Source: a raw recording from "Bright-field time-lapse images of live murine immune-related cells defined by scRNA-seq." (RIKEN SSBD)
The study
Single live mouse cells were filmed in bright field, then isolated by an automated cell picker and profiled by single-cell RNA sequencing, which gave each cell its type. One set covers three cell lines (T cell, leukemia, hematopoietic progenitor); the other covers primary peripheral blood mononuclear cells (CD4+ T, CD8+ T and B cells).

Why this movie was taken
It is one of many recordings pairing a cell's live appearance with its sequencing-defined type; it was not chosen for any event. It shows one primary CD4+ T cell. No treatment, stimulus or control is recorded; genotype is not given; medium, temperature and substrate are unknown. Single greyscale panel, Nikon Ti2-E, 20x objective, one focal plane. There is no reporter: brightness is optical contrast and depends on focus. 30 frames, 1 min apart, 0 to 29 min. The field is 32 x 32 µm, enlarged 4x (bicubic) from 100 x 100 pixels to 0.08 µm per pixel, so fine detail is limited; contrast is fixed and no frames were dropped or averaged. The crop appears re-centred on the cell in each frame (inferred), so travel across the dish cannot be read.

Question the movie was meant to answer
What do the shape, outline and internal texture of this cell look like over 29 min, and do they change?

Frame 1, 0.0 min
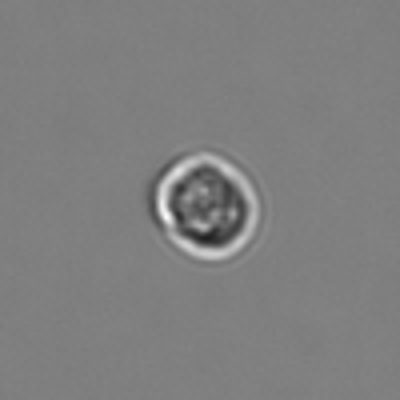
This is a single primary mouse CD4+ T cell, identified by the sequencing done after filming. A circulating helper T cell of this kind is usually small and quiescent. Its nucleus, rich in condensed chromatin, fills most of the cell, leaving a thin shell of cytoplasm with a few mitochondria and other organelles. Beneath the membrane, a cortex of actin and myosin, tied to the membrane by ERM proteins, holds the cell round and supports short microvilli. In other work, chemokine, adhesion or antigen-receptor signals loosen this cortex and drive actin polymerisation on one side, giving a leading edge and a trailing uropod. No stimulus is recorded here, so the movie asks how much the cell's shape and interior change on their own over half an hour.

At the start the cell looks intact and has no uropod or obvious front. It is about 7.3 µm across at its bright border and 8 µm at the outer edge, and about a tenth longer than wide. Freshly isolated human blood T cells average about 209 µm³, equal to a 7.4 µm sphere, and triple in volume on activation (PMC10225623), so the size suits a resting cell. One end is bluntly angular and one flank has a slight notch, so cortical tension is probably uneven. Next to the notch, a dark shadow hugs about a quarter of the outline. It could be a thin out-of-focus fold of membrane, a small particle against the cell, or optics. One frame cannot show whether these features are moving.

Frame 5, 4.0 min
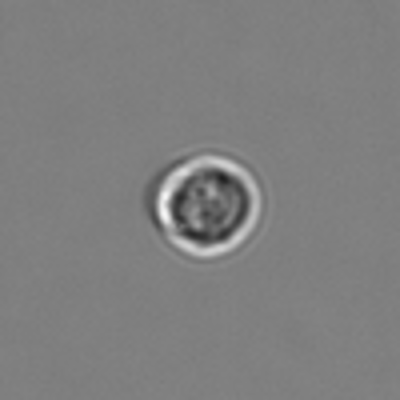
The T cell keeps remodelling its surface in small ways without committing to a front and a rear. The blunt angle at one end flattens within the first minute, leaving the cell rounder. A corner returns close to the same place at 3 min, when the cell is again about a tenth longer than wide, and other shallow corners appear elsewhere, while its mean width hardly changes. This fits a contractile actomyosin cortex whose local tension fluctuates and relaxes, rather than sustained actin polymerisation on one side.

The interior mottling also rearranges, though not at random: between 1 and 2 min much of the pattern survives but is turned by about 20°. The flank notch stays in nearly the same place, though faint at 3 min, so the nucleus and its surroundings may be turning inside a cell that is not itself tumbling. If the notch belongs to something pressed against the cell, however, the whole cell could have turned.

The shadow outside that flank is several times deeper than the fringe around the rest of the cell and ends sharply at the notch. At 4 min it reaches about 2 µm beyond the bright border, compared with 1.5 µm a minute earlier and about 1 µm on the opposite side. A thin, out-of-focus membrane fold that briefly spreads could do this, as could an adhering particle; a single plane cannot decide.

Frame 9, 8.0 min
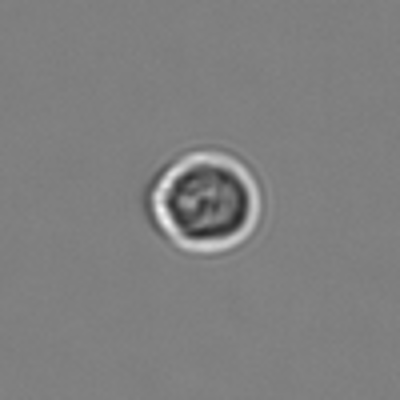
The T cell still has no lasting front, but its small surface deformations now favour one side. The flank with the outer shadow is drawn into a blunt corner at 5 min, rounds up by 6 min, and is angular again at 8 min, with flattened membrane on either side. A corner that forms and relaxes within a minute or two fits local changes in cortical tension, perhaps with brief actin-driven pushing or a weak attachment there. The shadow draws in from about 2 µm at 5 min to 1.4 µm at 7 min and is back to 1.8 µm at 8 min, so its reach rises and falls roughly with the corner. That is what a thin, out-of-focus fold on a working flank might do. A committed leading edge would be expected to keep extending, and this does not; the cell stays close to its earlier size.

Inside, the pattern changes from 4 to 6 min but is largely kept from 6 to 8 min, with a dark band persisting along one edge. Because the corner re-forms while the interior holds, local work by the cortex is a better explanation than rolling. The flank notch has slid slightly and largely flattened by 8 min, so it is a weaker landmark than before.

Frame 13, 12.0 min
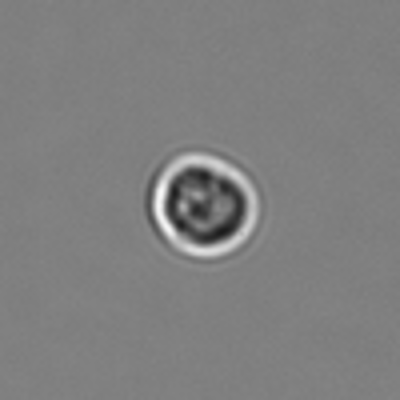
The T cell still shows no lasting front or rear, and the site of deformation has now shifted. The flank that formed a corner at 8 min rounds up by 9 min, is angular again at 10 min, then smooths out. By 12 min the opposite shoulder has flattened, even dipping slightly inward. The bias toward one flank was therefore not sustained. The cell keeps roughly the same size, so this looks like redistribution of shape under a fluctuating actomyosin cortex, without net spreading or swelling. Rolling could also bring a different contour into view.

The outer shadow stays on the same side and covers the same quarter of the outline while the contour changes. It reaches about 1.9 µm from the border at 10 to 11 min and draws back to 1.4 µm at 12 min. Its sharp ends and changing width suit a thin fold of membrane or an attached particle better than uneven illumination; another CD4+ T cell from the same plate has an even fringe all round. If the fold is anchored to the cell, the whole cell has not turned far in the plane.

Inside, the pattern is lost from 8 to 9 min, largely kept from 9 to 10 min, then changes again within a darker periphery. Organelle movement or nuclear rotation probably contributes, but out-of-plane rolling and small focus changes remain possible.

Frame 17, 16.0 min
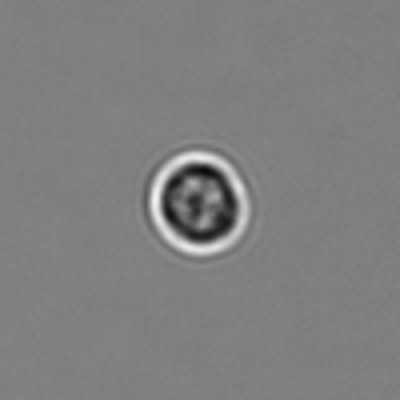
The T cell goes through its clearest deformation so far, then recovers. At 13 min the flattened shoulder deepens into an indentation and the cell becomes visibly oblong, about a fifth longer than wide and angular on the opposite flank. The outline and the interior pattern also turn together by some 10 to 20° during that minute, so a small roll of the whole cell accompanies the dent but is too small to create it. By 14 min the indentation has gone and that flank is a blunt corner; by 15 min the outline is nearly round, and at 16 min one side is flat and the cell slightly oval. Such quick reversal fits local actomyosin contraction followed by relaxation under cortical tension. Freshly isolated human T cells squeezed into a pipette likewise take 1 to 2 min to round up after release (PMC10225623). No uropod or lasting axis forms.

At 15 min a faint crescent reaches about 2 µm outside the formerly cornered flank, and at 16 min it is back to 1.2 to 1.3 µm. It lies where the outer shadow has been since the start, so the cell may have briefly extended a thin, out-of-focus ruffle or bleb there. The shadow as a whole is now weaker than in the first minutes.

Inside, the pattern is lost from 14 to 15 min and again by 16 min. A dark patch stays near the centre, but it could be dense chromatin, a nucleolus or simply light focused by the rounded cell, so it cannot rule out rolling.

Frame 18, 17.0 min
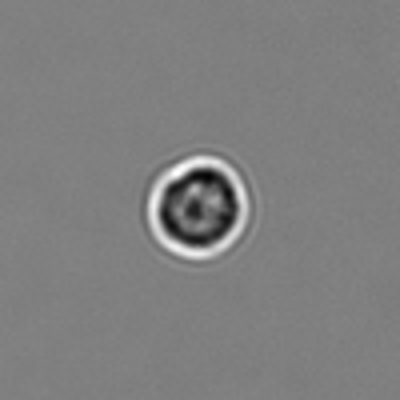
The T cell dents its surface again while its interior largely holds still. Within one minute a shallow indentation appears on one shoulder that was smoothly convex at 16 min, and the slightly flat side about a quarter of the way round the cell from it becomes rounder. The cell's overall size hardly changes, so shape is being redistributed without clear spreading or shrinkage. The border brightens at the dent, probably because the inward-curving membrane bends light differently there.

This time rolling is a weaker explanation. Two pale patches, the dark central patch and a dark patch near one edge keep nearly the same arrangement, although the central patch looks more compact and a third pale area fades. The long axis of the outline swings by roughly a quarter turn, yet the interior matches best with no turn at all, so local actomyosin contraction, or slackening of the neighbouring cortex, is more likely. Small organelle movements or a slight focus change could explain the remaining internal differences. One minute cannot show whether the dent will last, and no leading edge or uropod accompanies it.

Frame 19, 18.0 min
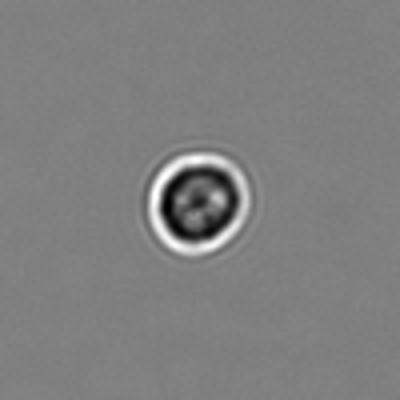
The T cell has lost the dent within a minute: the indented shoulder is smoothly convex again, while the opposite flank has flattened and dips very slightly inward. Its overall size is little changed, so this resembles the brief reversal at 13 to 14 min. Actomyosin tension probably relaxed at one site and rose at another, with nearly constant cell volume moving the contour. There is still no leading edge or uropod.

The dark central patch persists, but the pale area beside the former dent has faded and the one toward the neighbouring flank is brighter and more compact. Several interior patches and the brightest part of the border appear displaced the same way around the cell centre, by unequal amounts. A small rotation of the cell plus internal rearrangement could produce this, so rolling regains some weight. The darker, more even periphery may instead reflect a slight focus change.

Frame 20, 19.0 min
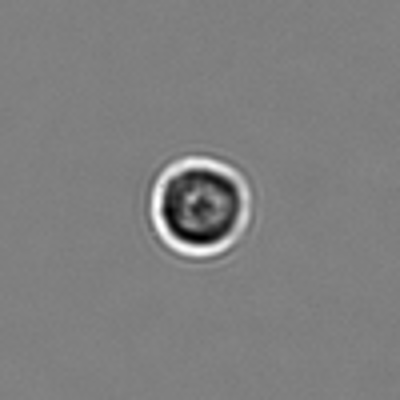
The T cell rounds up the flank that was flat at 18 min, while the neighbouring shoulder, toward the side of the compact pale patch, becomes straighter. Its size barely changes, so the cell again shifts shape without net spreading, and still without a leading edge or uropod. Actomyosin tension may have eased at one site and risen at the next.

The interior changes more than the outline. The compact pale patch is lost or has split into smaller pale spots around an irregular dark centre, and the dark periphery thickens on one side while turning greyer and mottled on the shoulder that was dented at 17 min. Rolling could carry both the flat side and the darkest rim around the cell, but the pale patches do not keep their arrangement, so a simple in-plane turn is not enough. Out-of-plane rolling, nuclear or organelle movement, or a focus shift could each contribute. The changed dark centre is therefore a poor landmark.

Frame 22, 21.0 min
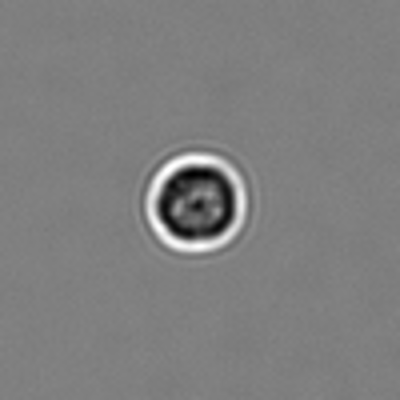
The T cell briefly becomes many-sided while its interior turns, then rounds up again. At 20 min several blunt corners separate straighter stretches of membrane, including one on the flank across from the darkest rim at 19 min. By 21 min these have softened into a nearly circular outline of about the same size. Several corners appearing together suggest that tension in the actomyosin cortex varied at several sites before evening out. A single leading edge would instead concentrate outward growth on one side, and none forms.

From 19 to 20 min the interior pattern is kept almost intact but turned by about 30°, one of the clearest rotations so far. The outline does not simply follow it, so either the nucleus and its surroundings turned inside the cortex or the whole cell rolled in the plane while the cortex reshaped. From 20 to 21 min pale patches on either side of a dark centre keep roughly the same arrangement, with a further turn of perhaps 10° the same way, while the arc beside the centre fades. A turn this small cannot by itself erase the corners, so relaxation of the cortex is still needed. The centre becomes smaller and darker as the rim becomes more even. Chromatin or organelle movement could contribute, but a slight focus shift, or a rounder cell focusing light differently, could do the same.

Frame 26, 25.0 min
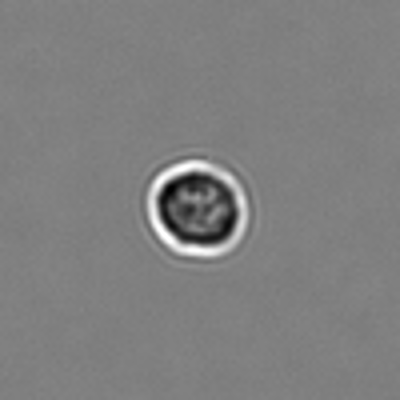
The T cell enters another bout of surface deformation and again fails to settle on a front. From its nearly round shape at 21 min, one flank flattens slightly at 22 min. It rounds up at 23 min as a neighbouring shoulder flattens, then flattens more clearly at 24 min, leaving the cell oblong, about 12 to 14% longer than wide. By 25 min the long axis lies nearly crosswise to its previous direction, with a blunt corner on one side and a shallow dent opposite. Size changes little, and no leading edge or uropod forms.

The interior holds from 21 to 22 min as the first flank flattens, which points to the cortex there, but changes by 23 min. From 23 to 24 min the dark centre and a pale patch beside a dark lobe of the rim seem to stay in place while the outline changes, although the rest of the pattern does not, so this is only weak evidence against rolling. From 24 to 25 min the interior pattern is lost as the axis switches. Turning the earlier pattern by the quarter turn that the outline would need does not recover it, so a simple in-plane rotation of the oblong cell is unlikely. Fresh cortical contraction with nuclear or organelle movement, or rolling out of the plane, could explain the switch.

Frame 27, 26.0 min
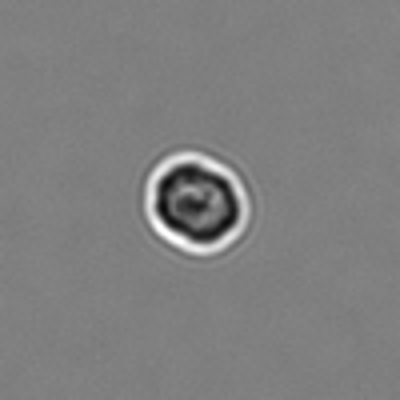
The T cell keeps its deformation for a second minute, staying oblong along roughly the same axis as at 25 min and becoming more angular. The membrane now dips slightly on two flattened flanks facing each other across the short axis: one dip lies close to the earlier dent, and the other has formed where the membrane was nearly straight. Stronger actomyosin tension on both flanks could squeeze the cell into this shape at nearly constant volume, probably accounting for its slight lengthening. Neither end narrows into a uropod or spreads into a leading edge, and these shallow dips are not evidence of a division furrow.

The dark centre has grown broader and darker beneath a pale arc, while the other pale patches have faded. Because the outer axis largely holds, a large in-plane turn is a weak explanation; nuclear or organelle movement, or some out-of-plane rolling, fits better. The dimmer border could also mean a slight focus shift, so the darker centre need not be chromatin condensing.

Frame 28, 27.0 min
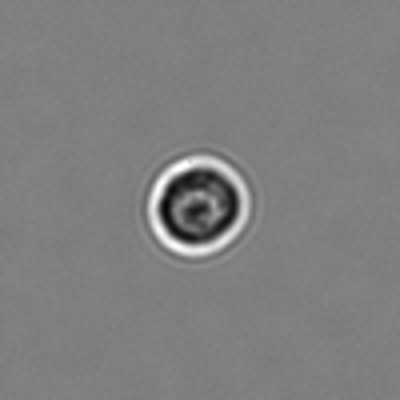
The T cell releases the squeezed shape it held at 25 to 26 min and is nearly round again. Both opposing dips have become convex within a minute, while the two ends of the former long axis are now slightly flattened, one of them along a fairly straight stretch of membrane. With overall size little changed, actomyosin tension probably eased on the dipped flanks and rose, or simply became relatively greater, at the old ends. The recovery also supports reading the dips as passing cortical deformations, with no furrow, leading edge or uropod.

A quarter turn of the cell could also move the flat sides this way, but the dark centre still lies beneath a pale arc in roughly the same orientation, which makes that unlikely. Some interior change remains: the arc reaches further around the centre, and the dark periphery beyond it is thicker and more mottled. Nuclear or organelle movement, a small out-of-plane roll or a slight focus shift could each explain this.

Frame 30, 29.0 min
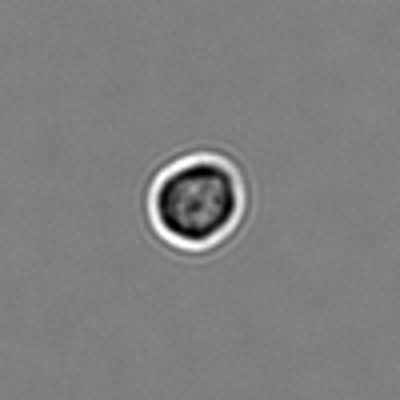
The T cell ends the movie intact, unpolarised and still deforming its surface. It stays nearly round through 28 min, then within a minute becomes many-sided and about a tenth longer than wide. One shoulder and the flank roughly opposite flatten, the latter near the stretch already fairly straight at 27 min, leaving a blunt corner beside it. Its mean width falls by about 3%, so uneven actomyosin tension over a nearly constant volume remains the likeliest cause.

Inside, the pale arc breaks into separate patches at 28 min, and the dark centre shrinks and fades by 29 min. From 27 to 28 min the interior fits slightly better if it has turned by about 40°, and the outline shifts a little the same way, so some rotation is possible; by 29 min the pattern is lost. A patch at the centre would stay put during an in-plane turn, so its persistence cannot exclude one. Organelle or nuclear movement, or a slight focus shift, could explain the rest.

Over 29 min, brief deformations shifted around the cell without a lasting leading edge, uropod or clear growth. The shadow that hugged one flank in the first quarter of an hour has gone, leaving an even fringe. This fits a quiescent cell with a dynamic cortex, but morphology alone cannot establish its activation state.

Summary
This resting-looking CD4+ T cell keeps changing shape without choosing a direction. Its actomyosin cortex, pulling on the membrane around a large nucleus, probably fluctuates in tension from place to place. Where tension rises or falls, the surface flattens, dents or corners, then recovers as tension evens out. Early on, shallow corners came and went, favouring one flank at 5 to 10 min, where a thin shadow outside the border also widened and narrowed; the shadow faded after about 15 min. A shoulder flattened at 12 min, dented at 13 min and recovered by 14 min; another dent appeared at 17 min and was gone at 18 min. The cell was many-sided at 20 min and nearly round at 21 min. Its longest deformation left it oblong at 24 min, switched axis by 25 min and held to 26 min, then relaxed at 27 min. It was many-sided again at 29 min. No uropod, lasting leading edge or division furrow formed. The interior mottling sometimes held still, sometimes turned by 10 to 30°, and often was lost within a minute, through organelle or nuclear movement, rolling or focus changes that bright field cannot separate.

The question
The movie answers the question partly. The outline is answered clearly: the cell stays compact, about 7 µm across at its border and 8 µm at its outer edge, and varies between nearly round (15, 21 and 22 min), slightly oblong (0, 3, 18 and 29 min, about a tenth longer than wide) and clearly oblong (13 min, about a fifth; 24 to 26 min, about a seventh), with corners at 20 and 29 min. These changes reverse, usually within one or two minutes, much as freshly isolated human T cells take 1 to 2 min to round up after being squeezed (PMC10225623). The interior is mottled and changes throughout, with pale patches around a dark centre at 12, 18 and 29 min, but its structures cannot be identified. Some neighbouring frames can be matched; longer tracking is not reliable. One focal plane cannot separate chromatin, organelles, rolling and focus. Shape alone does not show that this is a CD4+ cell or whether it is activated, and one cell cannot represent its type: other CD4+ T cells recorded in the same way elongate or put out large protrusions.

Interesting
1. The cell dents and recovers within about a minute at shifting sites (13 to 14, 17 to 18 min). This could be spontaneous cortical contractility without polarity; in suspended fibroblasts, myosin II forces deform the rounded cell (PMC4275901). I am confident of the shape changes, moderately of the cause. Image every few seconds with an F-actin reporter, with and without myosin II or ROCK inhibition.

2. The interior and the outline move partly independently. From 16 to 17 min the interior holds while the outline's axis swings; from 19 to 20 min the interior turns about 30° without the outline following; from 12 to 13 min both turn slightly together. Cortical deformation and nuclear or whole-cell rotation may alternate. Confidence in the turns is moderate, in their cause low. Track labelled DNA, mitochondria and surface landmarks in three dimensions.

3. For about 15 min a sharp-ended shadow covers the same quarter of the outline, its outer edge moving between about 1.3 and 2 µm from the border, then it is lost. Meanwhile the border brightens, mostly between 9 and 20 min, and the periphery darkens; late in the movie the cell appears a few percent narrower. The cell may have withdrawn a thin fold or loosened from the substrate and rounded up, or an attached particle may have left. Focus drift could explain the brighter border and smaller width, but uneven illumination explains the shadow poorly. Confidence in a biological cause is low to moderate. Test with focus-locked z-stacks, a membrane label, volume measurement and interference reflection of contact.

